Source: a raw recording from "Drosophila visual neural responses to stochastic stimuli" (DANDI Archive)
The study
The authors manipulate ion channel expression in single cell types of the fly's motion-detection circuit and ask how the timing of each input bears on the speed tuning of motion detection. Tm3 neurons are excitatory medulla inputs to the direction-selective T4 cells, which detect moving light edges.

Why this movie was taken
It is one of many recordings made to measure visual responses of identified neuron types in control and manipulated flies. This is a control female, no manipulation listed. Single panel: Tm3 axons in the optic lobe of a living fly with GCaMP6f (brighter when calcium rises), excited at 930 nm. The 59.69 s clip (195 frames, about 0.31 s apart) is an excerpt from a longer recording; each frame averages 4 raw frames, so faster changes are blurred. Times assume 13 Hz; the series header says 3 Hz, taken to be an error. Stored frames appear already motion-corrected, so black margins or jumps may occur. Light smoothing, fixed contrast, no bleaching correction; scale not recorded; orientation may be rotated or mirrored. The session used visual stimuli, but what was shown during this clip is not stored; stripes or uniform flicker are probably stray stimulus light. The clip was not chosen for its content and may be uneventful.

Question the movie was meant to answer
Does calcium in Tm3 axons change during a session with visual stimulation, and if so when, where and with what time course?

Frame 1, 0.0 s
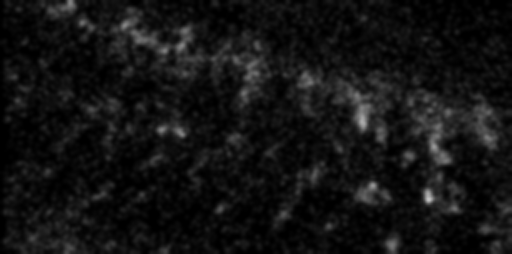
Tm3 neurons carry brightness increases from the outer medulla toward the motion detectors. In other work, the lamina cell L1 falls silent when light increases and releases less inhibitory glutamate, so Tm3 depolarizes. Voltage-gated channels then admit calcium into its terminals, which release acetylcholine onto T4 dendrites in medulla layer 10; the axon continues to the lobula. T4 compares inputs that differ in position and timing, so the ion channels that set how quickly Tm3 rises and decays could shape which speeds T4 prefers. GCaMP6f reports the calcium step of this chain, filtered by the indicator's own kinetics and here by frame averaging.

At this moment the Tm3 processes show weak, patchy fluorescence. An oblique band of arbors crosses the tissue, probably one medulla layer, with short columnar processes dropping from it and compact swellings deeper, probably axonal varicosities or terminals. The repeated spacing fits the medulla's retinotopic columns, each serving neighbouring points in visual space. A few swellings outshine the rest, but one frame cannot separate higher calcium from more indicator, thicker neurites or better focus. The state is best taken as a provisional baseline: whether any column is responding depends on how its signal changes next.

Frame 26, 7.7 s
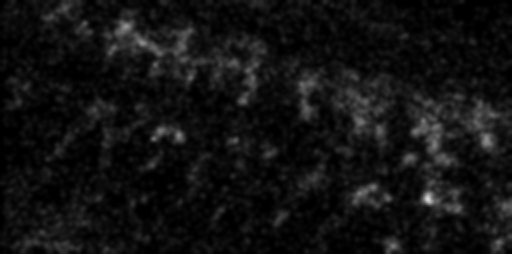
The Tm3 axons show no strong calcium response over these 7.7 s, but the columns on the better-labelled side step down together. For the first 3.5 s their arbors, the neighbouring deep terminal, the small varicosity between columns and the oblique axons are about 20-40% brighter than afterwards; the drop comes at about 3.7-4 s and the arbors stay low to 7.7 s. A shared fall in connected and unconnected processes could be the end of a weak calcium response that began before the clip, as Tm3 cells repolarize together. A change of focus could contribute.

On top of this the processes flicker without coordination. One varicosity brightens at 6.5 s while its neighbour fades, and by 7.7 s a deeper terminal is the brightest. With so few photons, noise and small movements explain such flicker as well as column-specific calcium does. That terminal was also bright at the start, which suggests more indicator or a thicker neurite. The arbors at the other end of the layer stay near their resting level, so the lower level from 4 s on is the better baseline.

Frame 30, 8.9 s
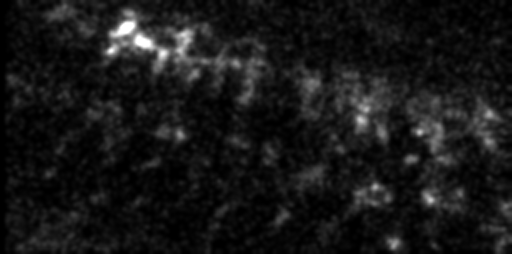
Tm3 arbors at one end of the layer undergo the first strong calcium rise of the clip. They creep up slightly over the preceding second or so, then brighten more than twofold between 8.6 and 8.9 s, so the main rise takes about one averaged frame. The same branches were already visible when faint, so a focus shift is unlikely to explain it. The signal is strongest in two adjoining swellings and weaker in the neighbouring branches.

Columns further along the layer brighten in the same averaged frame, but far less: the better-labelled middle column, its deep terminal, the next column's ring and the outermost column all gain. A shared onset fits a stimulus that reaches many columns at once, depolarizing their Tm3 cells and opening calcium channels, with one cell or small group responding much more strongly. It does not fit an edge recruiting columns one after another at this time resolution. Spontaneous activity could explain the strong local rise but not so easily the simultaneous weak one.

The paired swellings deeper in the tissue do not brighten yet. They may belong to other columns, or calcium there may rise later or less.

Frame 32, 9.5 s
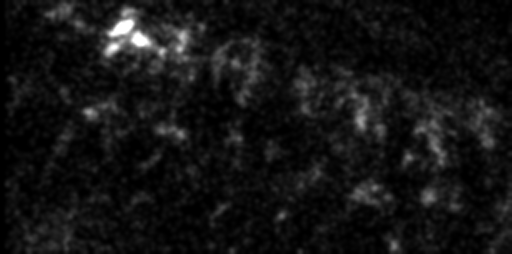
The calcium rise in the active Tm3 arbors reaches a first peak around 9.2 s and is largely sustained at 9.5 s, so influx and clearance may be close to balance, although GCaMP6f's own slow decay would also prolong the signal. The two main swellings broaden by 9.2 s, then shrink slightly while staying at the top of the display range, which hides their true peak. Branches toward the middle of the layer dim by 9.5 s, which could reflect different decay in separate branches.

The columns farther along lose much of the small gain they showed at 8.9 s. A rise followed by partial decay within about 0.6 s is the transient shape expected of Tm3 after a brightness increase (PMC6845231), so their weak response and the strong local one may share a trigger.

A deeper varicosity below the active arbors now brightens to about twice its earlier level. It climbs through 8.9, 9.2 and 9.5 s, so it is not a single noisy frame. It lags the arbors by roughly half a second, as a terminal of the same cell filling with calcium more slowly might, although another cell driven later would look the same.

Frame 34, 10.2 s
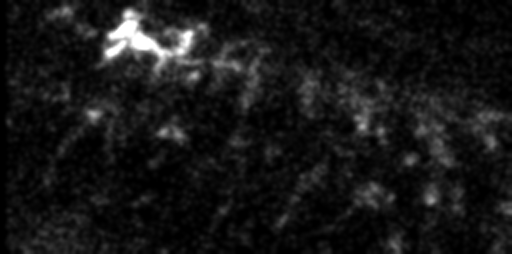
The active Tm3 arbors enter a second, larger calcium rise, so my earlier reading of a peak near 9.2 s with balanced influx and clearance was premature. Recovery begins by 9.8 s, when the branches toward the middle of the layer brighten again; by 10.2 s the main swellings are joined by bright neurites, and a thin lateral process becomes visible reaching toward the next column.

This continuity suggests that much of the signal belongs to one Tm3 cell, or a few overlapping ones, with depolarization spreading through connected branches and opening calcium channels along them. Renewed local brightening or spontaneous activity could drive it, as could abnormal calcium entry in one cell.

The deeper varicosity below the arbors peaks at 9.8 s at nearly three times its resting brightness, about a second after the arbors' onset, and stays high at 10.2 s. Calcium therefore rises in this deeper compartment too, where it would promote transmitter release if it is a terminal of the active cell; the connection itself is not visible. Columns farther along stay modestly above their level before 8.6 s, and some faint deep axons look clearer, to which a small focus change may contribute.

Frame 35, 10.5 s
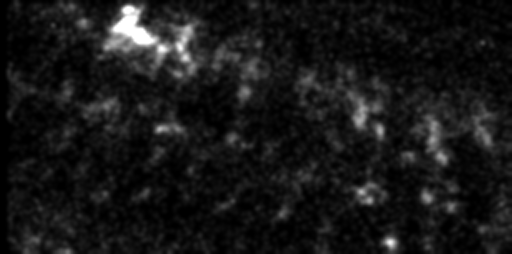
The active Tm3 arbors keep their calcium high in the two main swellings, while the branches around them lose much of their signal within one averaged frame. The lower lobe beside the swellings falls from saturated to faint, and the lateral process toward the next column is no longer visible. Thin neurites have much membrane for their volume, so pumps can clear their calcium faster than in thick swellings, but GCaMP6f's own decay makes so steep a drop hard to explain by clearance alone.

The branch toward the middle of the layer also changes form, from a loop to a beaded chain, and the faint deep axons fade. Tissue movement through the focal plane probably explains much of this, so the "second, larger rise" I reported at 10.2 s may have been partly a focus change. The deeper varicosity below the arbors dims from its peak but stays well above its resting level, so its calcium has probably not yet cleared.

A distant deep terminal brightens sharply, but in one frame this could also be focus. Other columns remain slightly brighter than before 8.6 s without a new rise.

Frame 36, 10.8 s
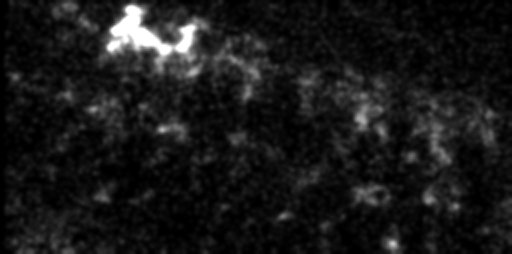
The active Tm3 arbors again show high calcium throughout their connected branches, about 2 s after onset. The lower lobe beside the main swellings returns from faint to saturated within one averaged frame, and the branch toward the middle of the layer changes from a beaded chain back to a bright, continuous hook that nearly joins the swellings.

The return of both signal and shape after a single dim frame fits tissue moving out of the focal plane and back, with calcium probably high all along. A fresh burst of calcium entry is also possible. The deeper varicosity and the columns farther along barely change from the last frame, both still somewhat above their resting level. These branches were faint before 8.9 s, so focus alone cannot explain their present brightness.

In other work Tm3 responds transiently to a full-field brightness step (PMC6845231), so this persistence suggests repeated local stimulation, such as continuing motion, spontaneous firing or impaired calcium control in one cell. The distant deep terminal that brightened at 10.5 s stays bright for this second averaged frame, so that change was not single-frame noise, although it could still be focus.

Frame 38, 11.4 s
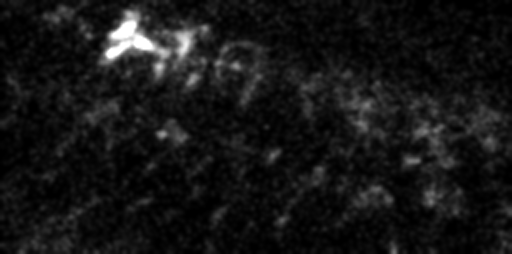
The active Tm3 arbors still hold high calcium in their main swellings about 2.5 s after onset, while the branch toward the middle of the layer begins to lose signal. That branch dims in two steps, from saturated at 10.8 s to intermediate by 11.4 s, and its link to the swellings fades with it. This slower fall suits calcium clearance and GCaMP6f decay better than the one-frame drop at 10.5 s did, and thin branches would be expected to clear first.

Focus is probably changing too. The lower lobe lengthens into a bright oblique process while the other branch fades, and thin oblique axons appear deeper in the tissue. The next column now shows a fine ring of neurites around a central spot, but it is hardly brighter than before, so this is better read as sharper arbor anatomy than as recruitment. Columns farther along fall back close to baseline.

The deeper varicosity below the active arbors has lost about half of its excess since 9.8 s but remains above its resting level, as do the paired varicosities by about a fifth. Activity is therefore not confined to the arbors in the layer.

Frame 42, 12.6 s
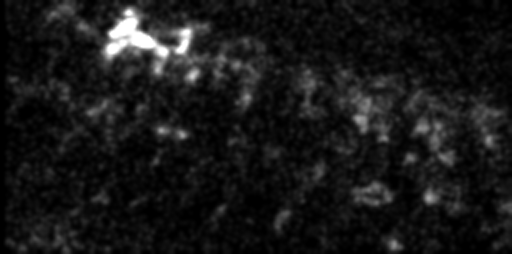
The active Tm3 arbors still hold high calcium about 3.7 s after onset, and their thinner branches regain signal after a brief dip. The branch toward the middle of the layer is weakest around 11.7-12.0 s, then recovers over the next two averaged frames along with the small varicosity linking it to the main swellings. My 11.4 s reading of this branch as clearing its calcium therefore described at most a temporary dip.

A stepwise recovery across connected branches could reflect renewed depolarization and calcium entry. However, the branches also sharpen, so a return to better focus probably contributes. The main swellings stay saturated, hiding any fluctuation that would help decide.

The deeper varicosity below the arbors climbs again with them, and the paired varicosities stay about a fifth above rest while resolving into two spots. Columns farther along also rise a little, the better-labelled middle column and its deep terminal among them. The strong activity is confined to one cell or a small group, but it runs alongside a weak elevation in many columns. No moving stimulus is evident from the order of activation.

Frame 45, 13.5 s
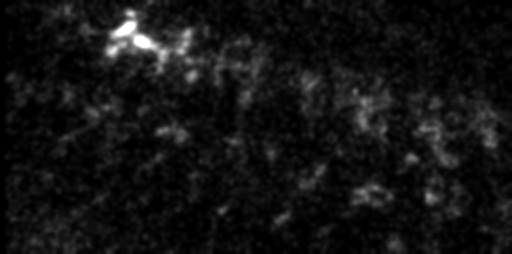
The active Tm3 arbors now lose calcium signal throughout their connected branches, after a brief maximum at 12.9 s. The lower lobe, the descending branch and the branch toward the middle of the layer all fade over the next two averaged frames. The two main swellings narrow and separate while their cores stay saturated. A graded, shared fall with the branch layout preserved suggests that calcium entry has slackened, probably because depolarization eased, letting pumps and GCaMP6f decay dominate.

The deeper varicosity below the arbors falls at the same time, from more than twice its resting level to about one and a half times, and the paired varicosities also begin to lose their small gain. The middle columns farther along slip back toward rest. A common turning point after about 4.5 s suggests that a drive shared by these cells has ended, though a small focus change may add to the loss.

The middle branch again turns from a solid hook into a chain of beads, this time gradually. Its beads may simply emerge as the signal leaves saturation, so I leaned too heavily on that shape change as evidence for movement at 10.5 s. Earlier dips reversed, so this may not be the end of the activity.

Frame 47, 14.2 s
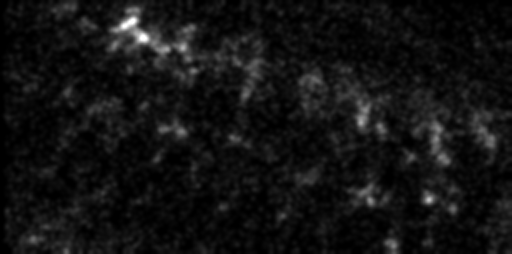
The active Tm3 arbors keep losing calcium about 5 s after onset, and the decline now reaches the two main swellings. Their saturated cores shrink by 13.8 s and are reduced to small spots by 14.2 s, while the branches around them approach the brightness of ordinary arbors. Calcium entry has probably fallen well below clearance as the cell repolarizes. The decline since 12.9 s looks slower than GCaMP6f decay alone would suggest, so entry may be tapering rather than stopping at once, although saturation hides the true peak.

The thin parts fade unevenly: the lower lobe drops within one averaged frame, whereas the middle branch briefly joins the swellings as a continuous curve before dimming. A small tissue shift probably contributes, but columns farther along keep a steady resting signal, so general focus loss or bleaching cannot explain the fall.

The paired deeper varicosities return to their level before the episode, and the deeper varicosity below the arbors is nearly back to its own. Their modest rise and fall matched the arbors in time, which fits a shared drive or a shared cell better than a constant baseline.

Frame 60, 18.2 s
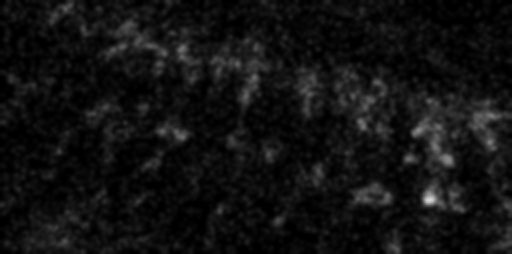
The active Tm3 arbors clear their remaining calcium and return to about baseline, ending an episode of roughly 7 s. The two main swellings lose their saturated cores by 14.8 s, leaving the whole arbor at a similar moderate brightness. It then fades more slowly through 15.4 s and blends with neighbouring columns by about 16-17 s, with no rebound by 18.2 s. Calcium entry has probably stopped or fallen to its resting level, leaving pumps, exchangers and GCaMP6f unbinding to produce the tail.

The same branches remain faintly visible, so the arbor has not simply left the focal plane. This recovery argues against lasting calcium overload, which weakens my suggestion of impaired calcium control, but spontaneous firing and prolonged stimulation both remain possible. The paired varicosities and the deeper varicosity below the arbors sit at rest as well.

One deep terminal at the far end of the layer behaves differently. It brightens at 16.9 s, dips, and by 18.2 s reaches the highest level it has shown, while its neighbours stay at rest. It could be a local calcium rise of its own, or a shift that centres this terminal in the focal plane.

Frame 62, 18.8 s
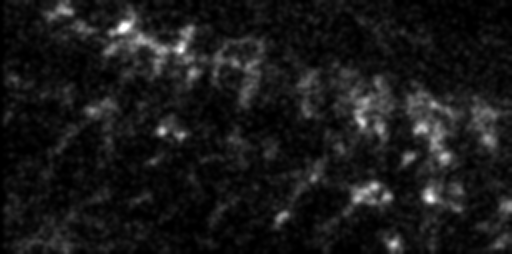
Tm3 processes brighten across many columns at once, the first strong population-wide response of the clip. They are at baseline or slightly dimmer at 18.5 s. By 18.8 s, one averaged frame later, the previously active end of the layer, the better-labelled columns at the other end, the oblique axons and several deep varicosities are all brighter; the deep terminal of the middle column doubles. A shared onset in arbors, axons and terminals is what a widespread brightness increase would produce, with many Tm3 cells depolarizing together and calcium entering both arbors and terminals. It comes about 10 s after the onset at 8.9 s, when the same columns rose more weakly.

The next column's ring of neurites reappears and the paired varicosities resolve into two spots, so focus may sharpen slightly. But earlier moments with the closest matching fine structure outside the strong episode, such as 1.2 s, were only about two-thirds as bright, so focus cannot account for most of the gain. The increase is uneven: a middle column gains less, and the far deep terminal, already bright at 18.5 s, hardly rises further. Columns therefore differ in their drive or in how much calcium they admit.

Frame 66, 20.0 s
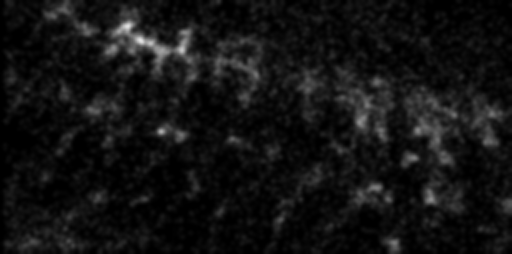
The Tm3 population now loses the signal it gained at 18.8 s, and the decline is smooth enough to favour a real, brief calcium response across many columns. The better-labelled columns and their deep terminals stay bright through 19.1-19.4 s, then fade together by 20.0 s. The next column's ring of neurites stays recognisable as it dims, so focus loss alone fits less well than calcium clearance with GCaMP6f decay. A pulse lasting about a second is what Tm3's transient response to brightening would produce, probably from a widespread light increase, although the stimulus is unknown.

Timing differs between parts. The previously active arbors climb further, peak around 19.1-19.4 s and remain well above baseline at 20.0 s, whereas several deep varicosities are brightest at 18.8 s. Those arbors may receive longer drive or admit more calcium. The oblique deep axon fades earlier than the columns, so a small focus change probably still contributes.

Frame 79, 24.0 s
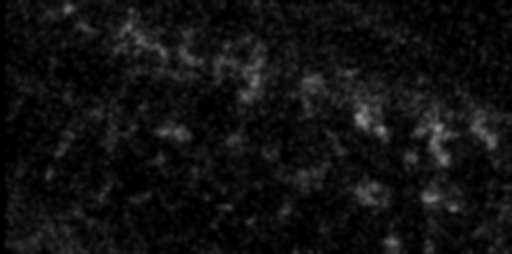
The previously active Tm3 arbors finish clearing their calcium, and no new strong response follows. Their signal falls quickly between 20.0 and 20.6 s, then fades slowly to about baseline by 22-23 s. The fast step is compatible with calcium entry having slackened and GCaMP6f decay dominating; the tail probably reflects residual calcium being pumped out. This second episode is shorter and weaker than the first, so drive to these cells was probably briefer or smaller.

The better-labelled middle column, its deep terminal, the small varicosity between columns and the next column's ring do not return to rest at 20 s. They hold a plateau roughly 20-30% above baseline until about 23.4 s, then step down together by 24.0 s. The population response thus has a sharp peak and a weaker sustained part, about 5 s in all, close to the length of the strong local episode before it. In other work Mi1, the partner input to T4, shows a peak and plateau to a 5 s flash, while Tm3's response is described as transient (PMC6845231); a stimulus that keeps moving could sustain Tm3 longer. Small alternations between neighbouring branches show that focus also shifts, but a shared end to the plateau is hard to explain that way.

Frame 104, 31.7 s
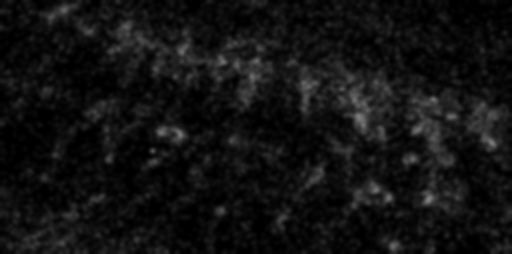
The strongly active Tm3 arbors stay at rest through this interval, but the middle columns give a third, weaker population response. From 24.6 to 28 s they sit at baseline. At about 28.6-28.9 s the better-labelled middle column, its deep terminal, the small varicosity between columns and the next column's ring brighten together by roughly 20-45%, and they remain elevated on average at 31.7 s. This onset comes 10 s after the one at 18.8 s and 20 s after the one at 8.9 s, which suggests a repeating drive, most simply a periodic visual stimulus that depolarizes many Tm3 cells.

Branch outlines flicker from frame to frame, so noise and small movements add to the signal, but independent flicker would not lift separate columns and terminals in the same frames. Neither the neighbouring better-labelled column nor the far deep terminal shows a clear gain, so the response is selective, as expected if receptive fields or labelling differ.

The arbors of the first two episodes hardly join in. Whatever made them respond so strongly, such as spontaneous firing or extra excitability, has gone, while their calcium control has clearly recovered.

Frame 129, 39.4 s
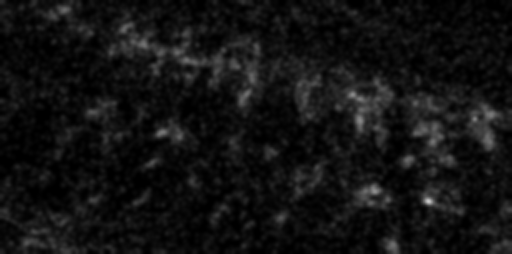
The Tm3 columns end their third weak response and begin a fourth. The middle column, its deep terminal and the small varicosity between columns stay raised until about 33.5 s, then fall together by 34.2 s, giving a response of about 5 s. They rest until 38.8 s. By 39.1-39.4 s the middle column, its terminal and the oblique axons are brighter again by about 20%, some 10 s after the previous onset. Tm3 cells therefore appear to be driven in a regular cycle of roughly 5 s active and 5 s resting, as a stimulus repeatedly switched on and off would produce.

The dimmest moment noted near 35.7 s is thus the resting half of the cycle, not bleaching. At 39.4 s one far deep terminal shows a compact bright spot, but it was as bright at 38.2 s and does not follow the cycle, so this is better read as noise, focus or its own small fluctuation.

The arbors of the first two episodes stay as faint as their neighbours. Their strong bouts began at the same phase as the weak responses but do not recur, so the stimulus alone does not seem sufficient to evoke them.

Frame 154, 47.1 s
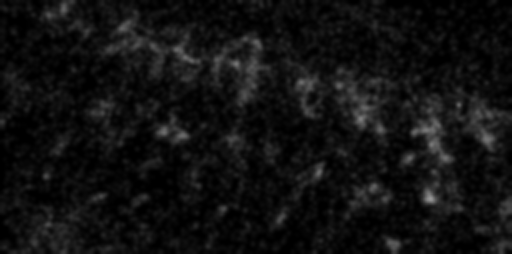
The fourth weak response of the Tm3 columns develops and ends within this interval. The middle column and the swelling below it are brightest around 40.3-40.9 s, its deep terminal and the small varicosity between columns stay raised, and all fall between 43.1 and 44.3 s and rest through 47.1 s. Calcium thus rises and clears in arbors and terminals on a similar schedule, about 4-5 s after an onset near 39.1 s. The fading of that terminal after 43.1 s fits the end of this response, not an independent fluctuation.

The far deep terminal does not take part. It dims by 42-43 s and partly brightens again at 45.8-47.1 s, when the responding columns are at rest, so its variation reflects noise, focus or separate activity. The column above it changes from a diffuse patch to a connected, branching neurite with little overall gain, which probably shows a different slice of the same arbor.

The arbors active in the first two episodes change outline but stay faint. The weak cycle therefore continues without drawing them back into strong activity.

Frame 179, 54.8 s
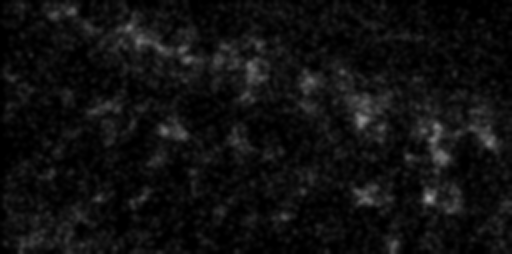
The middle Tm3 columns rest until about 48.6 s, then give a fifth weak response. The middle column, its deep terminal, the small varicosity between columns and the oblique axons rise together from about 49 s, stay roughly 20-30% above rest until about 53.2 s and fall by 53.8 s. Onset again comes about 10 s after the one before, so a repeating stimulus remains the simplest drive.

Focus changes run alongside. At 48.3 s, before this response, the neighbouring column, the outermost column and a second compact spot beside the far deep terminal look brighter, while the small varicosity and the oblique axons fade; a fine neurite linking the two columns appears, and it returns at 52.3 and 54.8 s. Such reciprocal exchange fits tissue moving between two depths of the same arbors. It explains why that neighbouring column is hard to read, but not the cycle in the middle column, which gains throughout the active half and loses throughout the resting half.

The arbors active in the first two episodes stay faint, reaching only a slightly more continuous line of neurites at 54.8 s. Their strong activity has not returned some 35 s after the second episode began.

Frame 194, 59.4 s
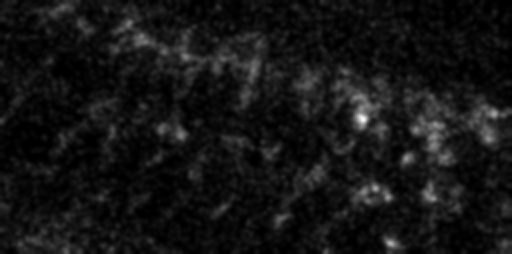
The Tm3 columns rest until 58.8 s, then begin a sixth response. By 59.1 s the middle column is clearly brighter, and by 59.4 s the shared gain is the largest since 19 s, about 60% over rest. A compact swelling in that column becomes the brightest in the tissue, and its deep terminal, the outermost column, the oblique axons and the small varicosity between columns gain with it. The onset falls 10 s after the one near 49 s, so this fits the repeating drive: many Tm3 cells depolarize together and calcium enters arbors and terminals.

Small focus changes continue, since the lower swelling of the neighbouring column fades and the far deep terminal does not rise. Yet the paired deep varicosities and oblique axons looked similar at 57.8 s, when the bright swelling and small varicosity were weaker, so depth alone does not explain the gain.

The arbors active in the first two episodes barely change. The strength of these population responses varies from cycle to cycle, and so does whether the strongly responding group joins them.

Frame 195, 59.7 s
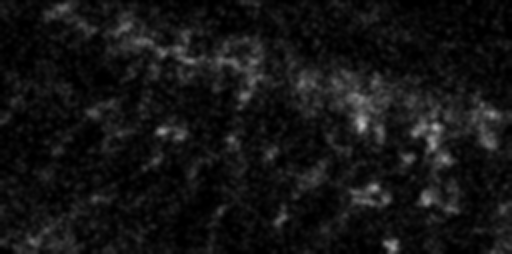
The middle Tm3 columns end the clip still responding, with calcium partly down from its peak. The brightest swelling, the deep terminal and the small varicosity lose signal between 59.4 and 59.7 s, but the shared level is still about 40% above rest, and the diffuse arbors above the swelling hold theirs. A sharp rise followed by partial decay is what a transient Tm3 response to a brightness increase looks like, with GCaMP6f slowing the fall. The clip stops before a plateau or a return to rest can be seen.

Fine changes remain that calcium does not explain: the neighbouring column changes from a beaded stack to a forked neurite, so small focus shifts and photon noise still shape single frames.

The arbors active earlier show a slightly more continuous line of neurites but no renewed bout. The clip therefore supports one strong local episode, a second weaker one accompanied by a strong population response, and a faint population response that returns about every 10 s. That regularity points to the visual stimulus, although the stimulus itself is not recorded here.

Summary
Tm3 neurons carry brightness increases through the medulla to T4. In other work, light reduces inhibitory glutamate from L1, Tm3 depolarizes, and calcium entry drives acetylcholine release onto T4. Here GCaMP6f reports only the calcium step.

Two patterns overlap. First, one small group of arbors at one end of the layer, probably one cell or a few, brightened sharply at 8.9 s. Its main swellings stayed saturated until about 14 s, calcium tapered from 12.9 s, and the arbor was at baseline by 16-17 s. A deeper varicosity below it rose nearly threefold, peaking at 9.8 s, and fell with it. The same group rose again more weakly at 18.8 s and recovered by 22-23 s. Second, many columns, chiefly in the better-labelled middle of the layer, brightened together at about 8.9, 18.8, 28.8, 39, 49 and 59 s. The 18.8 s response was strong, up to twofold, with a one-second peak and a plateau to about 23.4 s; most others were only 20-45%. Each completed response lasted about 5 s, with about 5 s of rest between.

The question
Yes, calcium changes, both locally and across columns. The 10.5 s frame shows intense local activity, 14.2 s its decline, 18.8 s a population response, and 24.0 s the return toward rest. Onset takes about one averaged frame (0.3 s); the strong local episode lasts about 7 s. The faint responses recur every 10 s or so, and at 59.7 s the sixth is still in progress. Three other Tm3 axon recordings from this dataset, one control and two with cacophony RNAi, show the same 10 s cycle of about 5 s active and 5 s resting, so a repeating visual stimulus is the likely drive. This remains an inference, because stimulus timing is not stored here. Focus shifts add flicker but cannot explain the 18.8 s gain, and in the later cycle rises far outnumber falls across the tissue. Saturation hides the first peak.

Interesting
1. The weak population response keeps a 10 s cycle through the clip, yet varies greatly in strength, being largest at 18.8 s. Changing stimulus content from one presentation to the next, or the fly's behavioural state, could explain this. I am fairly confident of the rhythm, less so of its cause. Aligning the full recording to the stimulus log would test it.

2. The strongly active group began both bouts in phase with the population but did not join the later cycles strongly. Suitable local contrast in only those presentations, or a temporary rise in excitability, could explain it. Confidence is high for the bouts and low for the cause. Repeated identical local flashes with voltage imaging would separate these.

3. The deeper varicosity lagged the arbors by about half a second to a second in the first bout but rose with them at 18.8 s, and the paired varicosities gained only about a fifth. They may be compartments of the same cell with different calcium entry, or other cells. Confidence is low because connectivity is unknown. Sparse labelling with a calcium-insensitive marker and fast volumetric imaging could trace the cell and correct for focus.

